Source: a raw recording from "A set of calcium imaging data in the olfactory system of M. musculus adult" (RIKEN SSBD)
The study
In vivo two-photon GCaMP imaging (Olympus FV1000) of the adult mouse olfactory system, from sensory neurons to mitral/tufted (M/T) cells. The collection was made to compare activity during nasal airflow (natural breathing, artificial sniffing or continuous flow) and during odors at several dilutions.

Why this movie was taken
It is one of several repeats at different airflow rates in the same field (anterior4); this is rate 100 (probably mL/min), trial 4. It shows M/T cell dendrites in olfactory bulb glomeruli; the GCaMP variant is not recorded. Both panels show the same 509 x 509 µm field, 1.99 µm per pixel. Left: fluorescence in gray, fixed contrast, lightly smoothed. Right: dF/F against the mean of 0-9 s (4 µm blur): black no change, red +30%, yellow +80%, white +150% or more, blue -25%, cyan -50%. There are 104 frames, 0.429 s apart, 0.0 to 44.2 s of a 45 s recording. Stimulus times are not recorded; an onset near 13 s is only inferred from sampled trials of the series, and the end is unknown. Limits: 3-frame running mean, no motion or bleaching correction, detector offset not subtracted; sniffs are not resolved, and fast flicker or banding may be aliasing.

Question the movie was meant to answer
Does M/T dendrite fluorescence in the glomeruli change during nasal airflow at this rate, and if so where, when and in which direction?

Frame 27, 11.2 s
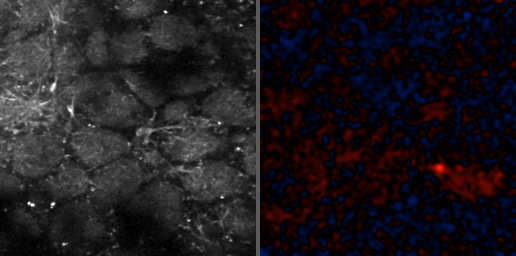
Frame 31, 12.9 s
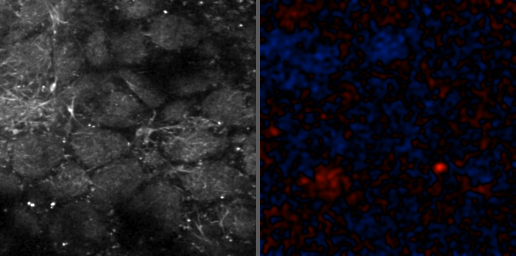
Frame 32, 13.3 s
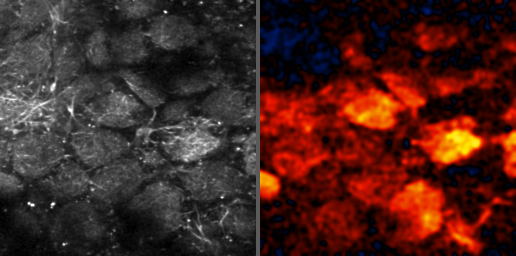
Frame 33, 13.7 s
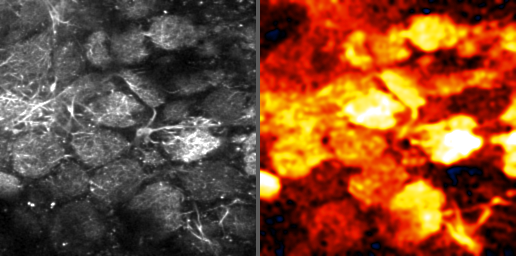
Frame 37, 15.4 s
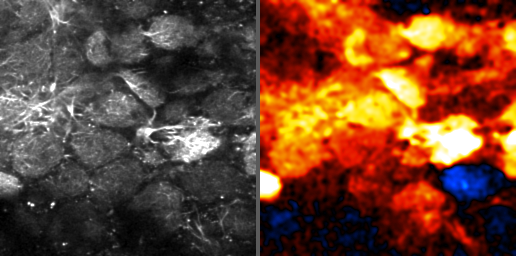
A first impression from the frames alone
One cell-sized compartment stays flat or slightly low during the airflow-associated response, then flashes alone later. Seen: a compact spot dips at 7.3 s. At 13.3-13.7 s the same position stays near or below baseline while dendrites and tufts around it rise by up to about +150%, and it remains a dark hole through about 15.9 s. It then brightens alone at about 19.7-20.2 s and again near 26.2 s, when surrounding neuropil is quiet or slightly low. The notes treat the hole and the later flashes as separate facts; the contact sheets place them at the same position. Inference: this could be a distinct cell, such as a tufted or juxtaglomerular cell, that is held down during the response and fires on other input. Less interesting options are a bright soma whose dF/F is diluted, a nucleus that excludes GCaMP, or an edge moving slightly.

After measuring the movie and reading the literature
One neuron flashes after its neighbours' airflow response
In one mouse's smell centre, a single small nerve cell responds little when nasal airflow lights up its surroundings, and in five of six recordings its largest flash comes several seconds later, although what causes this is not known.

The strongest version of this finding, a neuron inhibited by airflow that fires at a fixed time afterwards, is not established. There is no movie without airflow, stimulus times are missing, and the trial-to-trial alignment loses significance once both motion and focus are regressed out (r = 0.10, p = 0.07 for five trials; p = 0.49 for six). What remains is narrower.

The hole in the airflow response and the later flashes belong to one object, a bright soma about 10 x 16 um across below the border somata of the strongest glomerulus. In the main movie it rises 14% while the adjacent dendrite rises 345%, then flashes to +49% at 20 s and +37% at 26 s. Pixels that vary with it outside the response draw a soma and a thin winding neurite in 6 of 6 movies. The reader placed the spot at the base of the dendrites; it is a separate neuron beside them.

The hole is present in 6 of 6 movies. The cell's largest activity falls in the window after the response in 6 of 6 as measured and in 5 of 6 after correction; 100_2 fails. It also fires spontaneously, and I chose the window after seeing the data, so chance and slow drift still compete. At rate 300, where the mitral/tufted response lasts until 24 s, the cell stays 12% low and flashes at 26 s. That suggests release as surrounding activity fades, but it is one trial.

Inhibition is untested. Neuropil light contaminates the soma; with a conservative background the onset signal is flat to slightly positive, from -1% to +17%, and mild clipping in three movies could hide a little more. Methods that show a dip in all six probably over-subtract. The running mean and dF/F smoothing blur timing and outline but cannot create a soma-and-neurite shape or a flash seconds later. Cell type is inferred.

The record has no paper text, and the probable source, Iwata et al. 2017, could not be read. The nearest opened work, Homma et al. 2013, already describes juxtaglomerular neurons inhibited by odor, some with rebound, and rare OFF cells; clean-air suppression of tufted cells is also reported. What is left is one neuron in one mouse with a late flash in an odor-free airflow series. Rate 300 repeats, no-airflow trials and varied stimulus length would decide whether the flash follows airflow at all, and what it is locked to.

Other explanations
1. Diluted dF/F of a bright soma: partly true. The raw rise (11-35 units) equals or modestly exceeds the nearby rise (10-15 units), so the net onset is small, but silent, inhibited and weakly excited cannot be separated. Does not explain the flashes.
2. Nucleus or GCaMP-free hole: rejected, the spot is bright and flashes. Under 2%.
3. Motion or focus creating the object or the flash: unlikely, given a neuron-shaped correlation map and flashes that remain 0.32-0.51 after correction. About 5%. But drift may contribute to the apparent alignment across trials, since correction removes it; correction also uses signals that may follow the stimulus, so it could over-correct.
4. Spontaneous firing unrelated to airflow: spontaneous transients exist (2.6 s here, 4.3 s in 100_2). The late excess in 5 of 6 argues against it, but the window was chosen after seeing the data. About 30%.
5. OFF response to airflow end: untested; stimulus end is unknown. If airflow lasts about 10 s, as the rate 300 response hints, several flashes precede it. About 20%.
6. Display clipping hiding an onset rise: none in 100_4, 100_3 and 300_1; 7-9% of core pixels clipped at onset in 100_1, 100_2 and 50_1, so onset in those three is slightly underestimated. 
7. Astrocyte: unlikely given the neurite and second-scale transients. About 5%.

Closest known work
NEAREST: PMC3578271 (Homma et al. 2013; opened). In vivo juxtaglomerular neurons: of odor-responding cells 85% ON, 12% INHIBITED, 3% OFF; inhibited cells were continuously active and 4 of 7 rebounded after odor. Same: cell class, ongoing activity, later excess. Differs: odor, recovery at stimulus end, spikes recorded. Left as new: one cell's late flash in an odor-free airflow series.
PMC6597857 (opened): clean-air inhalation suppressed some superficial tufted and mitral cells (stated as a first report); presumptive periglomerular and short-axon cells almost never suppressed by odor. Differs: phasic single inhalations; no multi-second delayed flash in the passages read.
PMC6620393 (opened): vasopressin tufted cells inhibited by olfactory nerve stimulation in slices; 9 of 23 showed rebound spikes after hyperpolarising steps. A mechanism candidate only.
PMC13116878 (opened): basal glomerular activity depends on airflow.
PMC13379368 (opened): passages returned did not address this.
PMC6096045, PMC4219419 (not opened).

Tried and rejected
AGAINST MY READING: alignment across trials was r = 0.38, p = 0.0002 for five trials uncorrected, but r = 0.15, p = 0.02 after shift correction, r = 0.28, p = 0.0002 after the focus proxy, and r = 0.10, p = 0.07 after both. For six trials none of the corrected versions was significant (p = 0.21-0.49), as expected if rate 300 is later but equally if there is no locking. Aligning rate 300 to response end raised its correlation in 4 of 5 comparisons (0.49, 0.41, 0.02, 0.53, 0.38, against 0.20, -0.39, 0.16, -0.59, -0.57), but this is one trial, post hoc and not motion-corrected.
The five-trial late-minus-pre difference in the narrow 18.4-21.5 s window ranged from 0.08 to 0.48; rate 300 was -0.12.
Quadratic-interpolated background gave an onset fall in 6 of 6 but is dominated by bright dendrites. Neurite minus ring dipped in 6 of 6 (-11 +/- 2% SEM) but could reflect neurite volume displacing neuropil. Neither is used as proof of inhibition.
The 18-28 s test (p = 5e-5) was post hoc and uncorrected.
PROCESSING: the 3-frame running mean spreads flashes over about 1.3 s and mixes adjacent frames, so it cannot create gaps of 3-11 s. dF/F smoothing enlarges and displaces the hole, but the spot is flat in the gray panel too. Averaging across movies was used only for maps and masks; every movie is reported singly. 300_2 and 300_3 could not be opened (five-movie limit).

